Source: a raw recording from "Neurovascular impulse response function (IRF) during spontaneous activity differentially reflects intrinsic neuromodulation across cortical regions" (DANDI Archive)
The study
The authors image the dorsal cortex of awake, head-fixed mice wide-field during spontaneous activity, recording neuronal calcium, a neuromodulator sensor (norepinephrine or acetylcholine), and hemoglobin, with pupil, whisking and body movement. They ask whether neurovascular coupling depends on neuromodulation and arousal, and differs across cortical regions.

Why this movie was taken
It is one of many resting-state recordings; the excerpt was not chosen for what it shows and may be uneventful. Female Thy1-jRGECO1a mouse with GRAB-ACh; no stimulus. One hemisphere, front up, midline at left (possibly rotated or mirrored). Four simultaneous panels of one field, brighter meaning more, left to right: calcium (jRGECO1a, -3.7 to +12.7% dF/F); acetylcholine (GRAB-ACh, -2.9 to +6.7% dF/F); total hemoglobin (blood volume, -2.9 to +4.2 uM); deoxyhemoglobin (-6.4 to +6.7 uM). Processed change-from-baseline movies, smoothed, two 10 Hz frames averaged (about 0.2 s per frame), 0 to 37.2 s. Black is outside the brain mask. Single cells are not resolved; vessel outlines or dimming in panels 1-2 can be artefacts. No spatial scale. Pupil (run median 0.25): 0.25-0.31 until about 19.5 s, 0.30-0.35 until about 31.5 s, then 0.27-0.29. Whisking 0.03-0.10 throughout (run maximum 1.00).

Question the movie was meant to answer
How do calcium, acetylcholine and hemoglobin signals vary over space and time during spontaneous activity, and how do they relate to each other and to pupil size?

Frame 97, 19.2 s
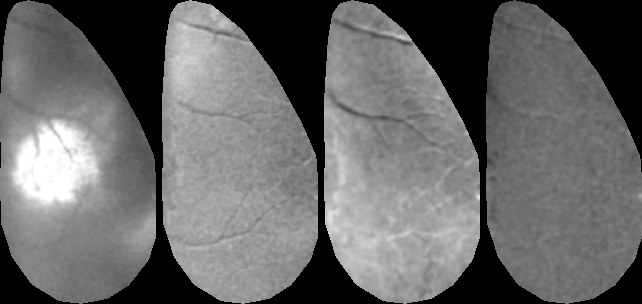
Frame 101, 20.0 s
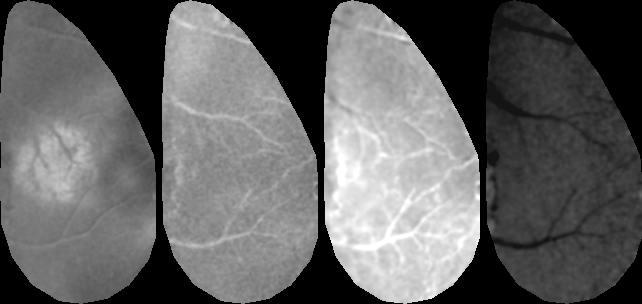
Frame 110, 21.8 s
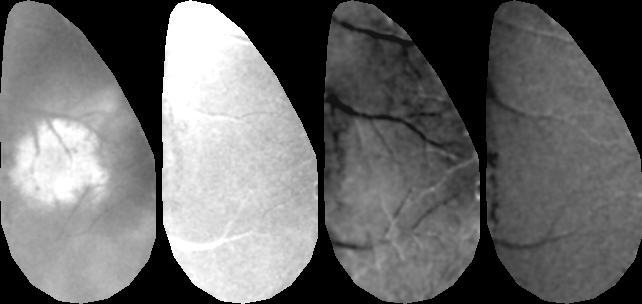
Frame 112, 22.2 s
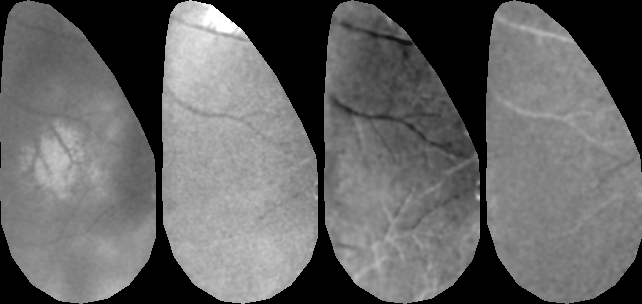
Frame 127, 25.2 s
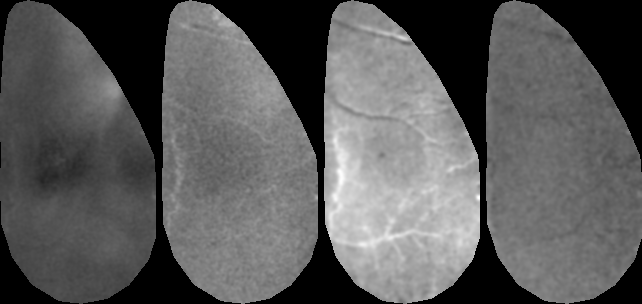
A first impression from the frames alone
A two-burst sequence occurs twice, with maximal acetylcholine on the second burst. Seen: a strong medial burst with a moderate acetylcholine rise (19.2 and 26.4 s) is followed by a large blood filling (20.0 and 27.6 s), a shutdown or shrinkage of the patch (21.2 and 28.2 s), then a second burst with hemisphere-wide acetylcholine and depleted frontal vessels (21.8 and 28.6 s), then loss of firing. The second burst comes about 2.2-2.6 s after the first. Calcium is similar in the two bursts but acetylcholine is far higher in the second, so acetylcholine is not a fixed-gain copy of medial firing. Inference: this could be one composite behaviour, such as a postural adjustment, or a build-up of basal forebrain drive across the sequence. With only two examples it may be chance.

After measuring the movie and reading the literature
Paired brain bursts: acetylcholine rise mostly not repeated
In a resting mouse, acetylcholine climbed well above its earlier level on the second of two bursts of brain activity in one of two episodes, while in the other it was already almost as high near the start, and none of five other recordings showed the same paired sequence.

Two tests the claim needs could not be run: alignment to body movement, because no trace was supplied, and pairing statistics over full runs. Cause is therefore untested.

What is seen: the medial patch fires strongly in two episodes, about 19-22 s and 26-29 s, and cortex-wide acetylcholine rises with both. The full sequence, moderate acetylcholine, shutdown, then a second burst with far more, occurs in one of these two episodes and in none of five other movies.

In episode one the patch falls to 1.5% at 21.2 s and is active again at 21.6-22.2 s. Frontal acetylcholine is 3.6% at onset, 5.0% before the gap and at least 6.5% at 21.8 s, where the panel clips. In episode two the patch never shuts down. Acetylcholine is already 5.7% at 26.6 s against 6.2% at 28.6 s, and posterior values are equal. The blood-volume collapse is deeper on the first part. Comparing 26.4 s, a rising frame, with 28.6 s, a peak, explains most of the apparent repeat.

Calcium is similar only in the partly clipped core; outside the patch its maximum is larger on the second burst in both episodes. Acetylcholine follows patch calcium at r 0.90 with no measurable lag, and calcium outside the patch adds to the prediction here. A model fitted without episode one predicts most of its rise, but misses about one point at 21.8 s and over-predicts 27.6 s.

Several measurements go against a pure tracking account. Recent patch calcium predicts hemisphere acetylcholine beyond current calcium here and in three of six movies overall. Acetylcholine rises while patch calcium falls in three of eight bouts, including episode one. Outside-patch calcium helps predict frontal acetylcholine in only two of six movies. Some build-up within bouts, or slow sensor decay, therefore remains possible. Episode two and the same mouse's other run do not show it. 'Not a fixed-gain copy of patch firing' stands for this clip.

Optics matter too. Acetylcholine maxima fall on or just after hemoglobin drops, vessel outlines follow deoxyhemoglobin, and a vessel-based correction preserves the first episode's rise but reverses the second's. Once calcium is included, hemoglobin adds little here, so imperfect correction may shape peaks without creating the episodes.

The dataset abstract does not mention such a sequence; the full paper was not found. The nearest opened paper, PMC11177117, reports high spontaneous calcium-acetylcholine correlation, and PMC10238096 and PMC13251989 report cholinergic signals rising with movement and sustained in bouts. The movie is best read as two multi-peaked arousal or movement episodes of a known kind; a single episode remains as a hint of build-up.

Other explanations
1. Build-up within a bout, from cumulating basal forebrain drive or slow sensor decay, which these data cannot separate (about 25%, raised from 10%). FOR: history term in 3 of 6 movies for hemisphere ACh and 2 of 6 for frontal ACh; ACh rises with falling patch calcium in 3 of 8 bouts. AGAINST: episode 2 is nearly maximal 0.2 s after onset and has half-bout means of 4.8 then 4.6%; the same mouse's other run is a plateau; no history effect in 3 of 6 movies.
2. Residual haemodynamic or motion error shaping the ACh peaks (about 35% as a contributor, about 10% as sole cause). FOR: maxima fall on or one frame after HbT collapses; 0.4 s changes in ACh and HbT correlate at -0.41 here and negatively in 5 of 6 movies; vessels in the ACh panel follow HbR (-0.72 %/uM, R2 0.59); tissue HbT coefficients are not negligible in 2 of 4 ROIs (patch -0.47, posterior -0.24). Given calcium, HbT relates to ACh in Thy1_260 (-0.69) and weakly in Thy1_153 (+0.26). AGAINST: here the HbT term given calcium is not significant (-0.05 frontal, -0.14 hemisphere). Vessel-slope correction keeps episode 1's frontal rise (2.2 then 4.8%) but reverses episode 2 (6.2 then 4.3%).
3. One stereotyped behaviour with a fixed interval (about 5%). AGAINST: the two episodes differ in structure; no repeat. Untested against body movement.
4. Frame choice: a rising frame compared with a peak frame accounts for most of the second example (about 85% for that part).

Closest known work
Nearest, opened: PMC11177117 (passages read), whose authors include Rauscher, Devor and Thunemann, with jRGECO1a, GRAB-ACh3.0 and hemoglobin in awake mice. Same: high spontaneous Ca-ACh correlation in secondary motor cortex; haemodynamic correction of the green signal. Differs: no burst-by-burst ordering in the passages read.
PMC10238096 (passages read). Same: cholinergic axons rise sharply at facial movement onset, fall over 1-2 s and stay active in longer bouts, broadly across dorsal cortex. Differs: axon calcium, no hemoglobin.
PMC13251989 (passages read). Same: twitches bring phasic ACh, whisking bouts sustained ACh. Differs: photometry, no calcium maps.
PMC11281783 and PMC8802326: search results only, not opened.
Left as new: only one episode in which ACh rises while patch calcium does not, which is not enough for a claim.

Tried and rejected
- 'Second burst gets far more ACh': 1 of 2 episodes.
- 'ACh simply follows spread of calcium': narrowed, because for frontal ACh outside calcium adds in only 2 of 6 movies.
- 'No memory needed': withdrawn, because a history term survives in this movie. P values are uncorrected for multiple tests, with a floor of 0.006.
- Pairing interval: no fixed value; n too small.
- Vessel-slope correction: used only as a bound, probably too strong for tissue.
- Motion proxy: no decisive jump (z 3.0 at 26.6 s), but its sensitivity is unproven, so a weak null. A first attempt crashed.
- Quiet-trained linear gain over-predicts 27.6 s (8.7 against 4.6), so a strict fixed gain is rejected.
- PROCESSING: clipping limits peak comparison (calcium core, and frontal ACh at 21.8 s). Averaging two 10 Hz frames blurs onsets and dips by up to 0.2 s. Haemodynamic correction could alter peaks. Excerpting leaves two episodes, so chance is not excluded. None of these would create the two calcium episodes themselves (inference).

